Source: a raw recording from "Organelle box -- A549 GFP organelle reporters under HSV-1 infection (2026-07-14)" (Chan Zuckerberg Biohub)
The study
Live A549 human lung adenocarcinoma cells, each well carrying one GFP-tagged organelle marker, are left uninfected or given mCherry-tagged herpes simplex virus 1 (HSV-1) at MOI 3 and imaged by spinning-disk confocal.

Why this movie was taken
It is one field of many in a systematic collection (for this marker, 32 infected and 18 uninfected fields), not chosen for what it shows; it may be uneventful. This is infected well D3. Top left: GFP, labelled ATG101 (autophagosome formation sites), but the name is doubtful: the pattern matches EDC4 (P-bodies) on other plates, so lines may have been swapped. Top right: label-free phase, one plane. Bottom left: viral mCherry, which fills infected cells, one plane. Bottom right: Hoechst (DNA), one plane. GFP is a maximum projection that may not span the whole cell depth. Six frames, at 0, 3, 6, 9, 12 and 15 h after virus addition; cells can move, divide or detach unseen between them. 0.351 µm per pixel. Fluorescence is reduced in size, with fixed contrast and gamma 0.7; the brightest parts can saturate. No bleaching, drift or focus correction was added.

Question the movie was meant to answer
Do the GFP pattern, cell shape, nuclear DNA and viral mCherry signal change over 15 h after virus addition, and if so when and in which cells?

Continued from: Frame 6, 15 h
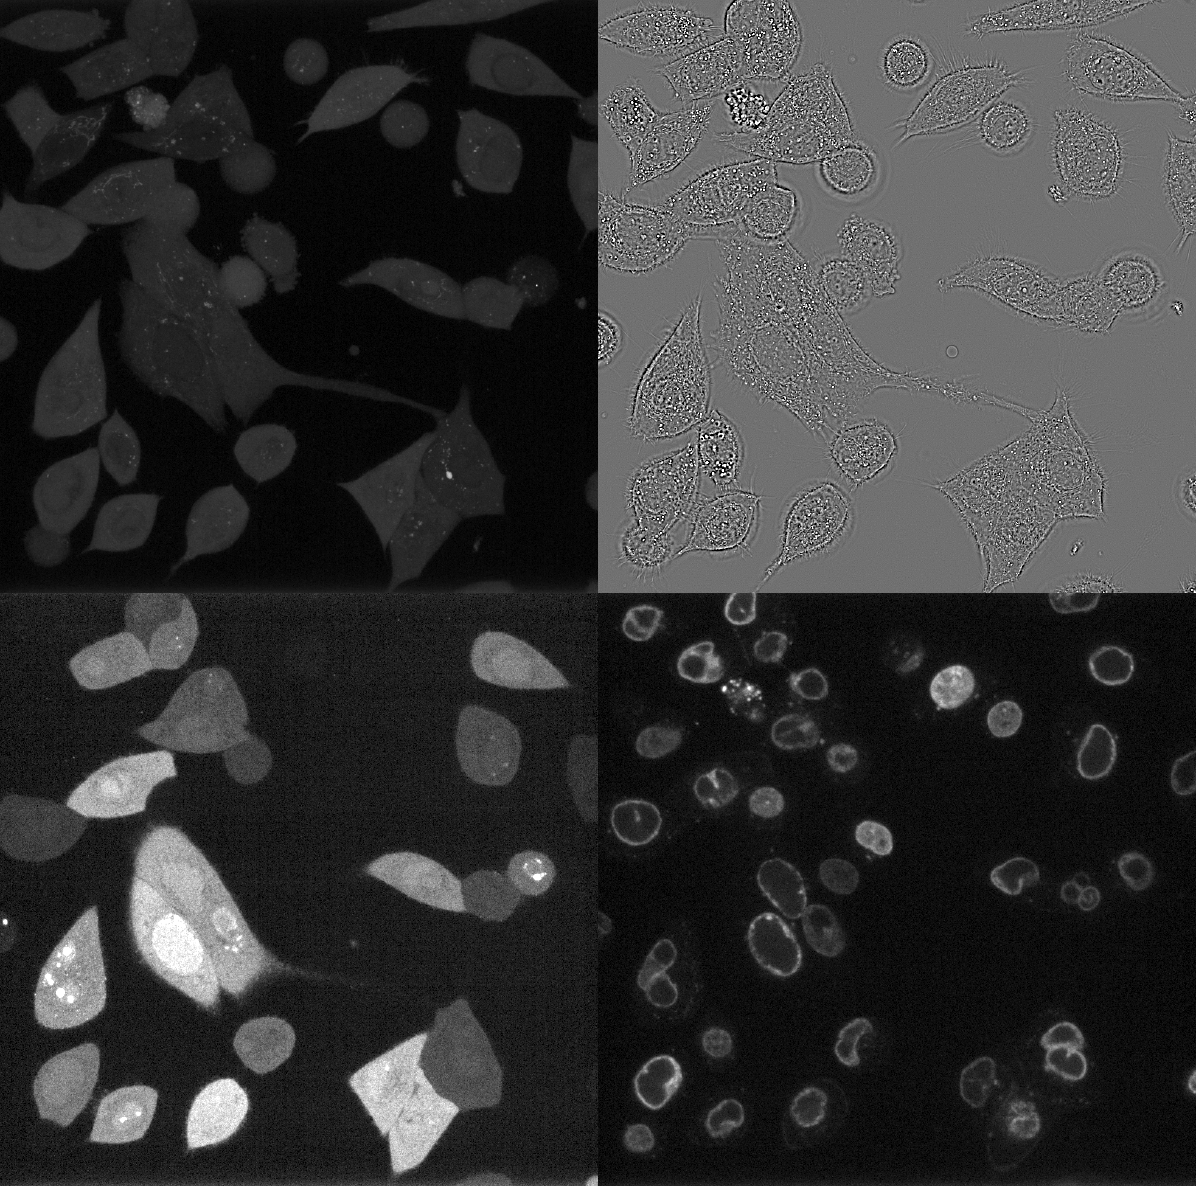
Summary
In other work, HSV-1 delivers its DNA to the nucleus, where growing replication compartments push host chromatin outward [PMC6832731] while viral proteins remodel the cell. Here, the A549 cells began spread, with textured nuclei and many GFP puncta (0 h). By 3 h most had fewer puncta, as in uninfected fields, and some had retracted; one cell was probably dividing. Viral expression first appeared at 6 h in four retracted cells, when cells covered about half the field instead of three quarters. By 9 h it had reached about seventeen, and roughly a third of nuclei were Hoechst rims around dark interiors, probably because replication compartments displaced host DNA. At 12 h expression strengthened, mCherry bodies appeared in nuclei, two pairs of cells seemed to have fused, and GFP threads appeared; one small cell without mCherry died with fragmented DNA. By 15 h most cells were positive, nearly half the nuclei had dark centres, and mCherry was concentrated in some. Infection advanced asynchronously, and many touching cells kept sharp mCherry borders, so fusion was limited.

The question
Largely answered. Viral mCherry rises from 6 to 15 h, at different times in different cells. Nuclear DNA changes from 9 h, mainly in cells that are or become positive; uninfected nuclei stay filled. Cell shape changes from 3 h: infected-well cells retract to about 38% cover by 15 h, while uninfected cells spread and divide, so retraction is linked to virus exposure. In single cells shape is a poor marker, because some round before mCherry and some later regain angles. The early loss of GFP puncta is not viral, as uninfected fields show it too. The diffuse GFP pool keeps falling, to about 58% of its start, whereas in uninfected fields it recovers after 3 h; bleaching alone is therefore unlikely, and viral shutoff of host mRNA is a possible cause. The marker's identity remains unresolved.

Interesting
1. Some infected cells appear to fuse. By 12 h two pairs, each with a sharp mCherry difference at 9 h, had become single outlines with two nuclei and even mCherry; in one, GFP levels evened too. A third pair may have followed by 15 h. I am fairly confident for the first two, less for the third. Test with a membrane dye, minute-scale imaging and a fusion-blocking antibody to gD or gH.

2. GFP changes from puncta to threads. From 12 h some cells, with and without mCherry, carry curved threads or networks near the nucleus. They also occur in two other infected fields but were not seen in three uninfected ones. Threads are unlike ordinary round P-bodies; the marker may gather on a tubular organelle. I am confident of the form, not of its cause. Test with mitochondrial, ER and DCP1A or LC3 co-labels.

3. The tagged product becomes nuclear. One bright cell went from small dots at its nucleus (9 h) to large nuclear bodies (12 h) to a strong signal filling the nucleus (15 h). Nuclear build-up is clear, but near-saturation and a single plane cannot show whether the bodies dissolved. Test with shorter exposures, z-stacks, photobleaching and capsid staining.

